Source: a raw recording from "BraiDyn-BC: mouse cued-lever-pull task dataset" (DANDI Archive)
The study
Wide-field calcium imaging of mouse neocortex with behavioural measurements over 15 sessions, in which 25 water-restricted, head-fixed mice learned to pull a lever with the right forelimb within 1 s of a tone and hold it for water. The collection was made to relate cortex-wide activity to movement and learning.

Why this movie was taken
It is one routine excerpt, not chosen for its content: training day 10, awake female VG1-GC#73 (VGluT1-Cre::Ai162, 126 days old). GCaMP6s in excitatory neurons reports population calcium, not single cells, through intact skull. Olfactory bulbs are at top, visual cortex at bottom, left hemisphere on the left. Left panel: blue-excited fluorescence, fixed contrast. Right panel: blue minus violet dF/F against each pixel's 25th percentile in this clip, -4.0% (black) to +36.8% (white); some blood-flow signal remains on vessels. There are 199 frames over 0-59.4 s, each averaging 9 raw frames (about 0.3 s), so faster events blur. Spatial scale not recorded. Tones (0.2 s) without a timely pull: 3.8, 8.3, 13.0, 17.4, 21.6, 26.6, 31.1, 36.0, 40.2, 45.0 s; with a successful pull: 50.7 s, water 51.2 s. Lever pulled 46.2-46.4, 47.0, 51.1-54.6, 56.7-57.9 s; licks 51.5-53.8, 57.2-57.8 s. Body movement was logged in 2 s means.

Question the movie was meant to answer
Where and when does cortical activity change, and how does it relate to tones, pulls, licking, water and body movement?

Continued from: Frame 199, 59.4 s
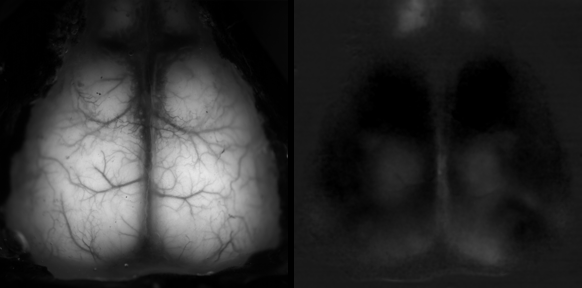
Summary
Excitatory neurons in the dorsal neocortex are linked by thalamic, long-range and callosal connections, so firing often rises and falls across both hemispheres together; GCaMP6s reports this as pooled, slowly decaying calcium. The cortex was active before any tone (0-0.6 s, limb, trunk and posterolateral areas). Until about 35 s it moved among short events, often frontal-lateral activity with limb cortex low (15.0, 19.2, 23.1 s). Strong limb and trunk events followed at 36.0-36.6 and 40.5-41.7 s, the second with a left forelimb bias although no pull was logged; each ended in frontal and visual lows. From 44.7 s limb cortex activated again, and around the late pull (45.9-46.5 s) left forelimb cortex clearly outweighed the right. The rewarded pull gave a smaller left focus (51.0-51.6 s), then bilateral activity that favoured right forelimb cortex during holding, and a broad surge at lever release (54.6-54.9 s). The uncued pull (56.7 s) was broad and bilateral. Frontal lows followed each pulling bout (48.0-48.6, 56.1-56.4, 59.1-59.4 s).

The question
Partly answered. Limb signal follows body movement best: across 2 s means the rank correlation is about 0.8, and about 0.6 for 2-44 s, before any pull, whereas medial frontal signal shows no relation in that quieter period. Pulls coincide with the largest activations, left-biased at 45.9-46.5 and 51.0-51.6 s, bilateral from 56.7 s. Missed tones usually precede a brief, often small limb rise: in eight of the first nine, limb signal peaks within about 1 s (for example 4.2, 8.7, 13.5, 31.5 s), more often than with shuffled tone timing. Some rises began before the tone (26.4 s frontal, 35.7 s limb), the fifth tone lacked one, and two other clips of this mouse without pulls did not clearly repeat it. Frontal and probable mouth areas are active around licking (51.3-52.8, 57.3-57.9 s), but water, licking and holding overlap in the single rewarded trial. Sagittal sinus flashes (45.3, 51.0-52.2, 54.9, 56.7-57.6 s) reflect blood rather than neurons; images stayed registered to about a tenth of a pixel, so sideways brain motion is not the main cause.

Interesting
1. Tones may trigger small body movements even when the mouse does not pull. Sounds evoke stereotyped movements and matching cortical activity in other mice (PMC9905016), and the limb timing here fits. Confidence is modest: nine tones, no video, and no clear repeat in the other clips. Test by averaging all missed tones in the session with paw and whisker tracking.

2. Left forelimb cortex dominated for two pulls, but also at 41 s without a pull, and not for holding or the uncued pull. A right-limb movement below lever threshold could explain 41 s; bracing or left-limb movement could mask the command elsewhere. Confidence is low. Test with paw tracking, muscle recordings and one-sided silencing.

3. Frontal and visual lows tended to follow limb activation by about 0.6-1 s, with or without pulling, so they do not mark the end of an attempt. Raw fluorescence often falls too (37.5, 42.3, 48.6, 59.4 s), which favours reduced firing, but the 56.4 s frontal low depends largely on violet subtraction. I am moderately sure of the order within this clip, less of the cause; the visual lag was absent in the two other clips of this mouse. Test across sessions with better haemodynamic correction and interneuron recordings.

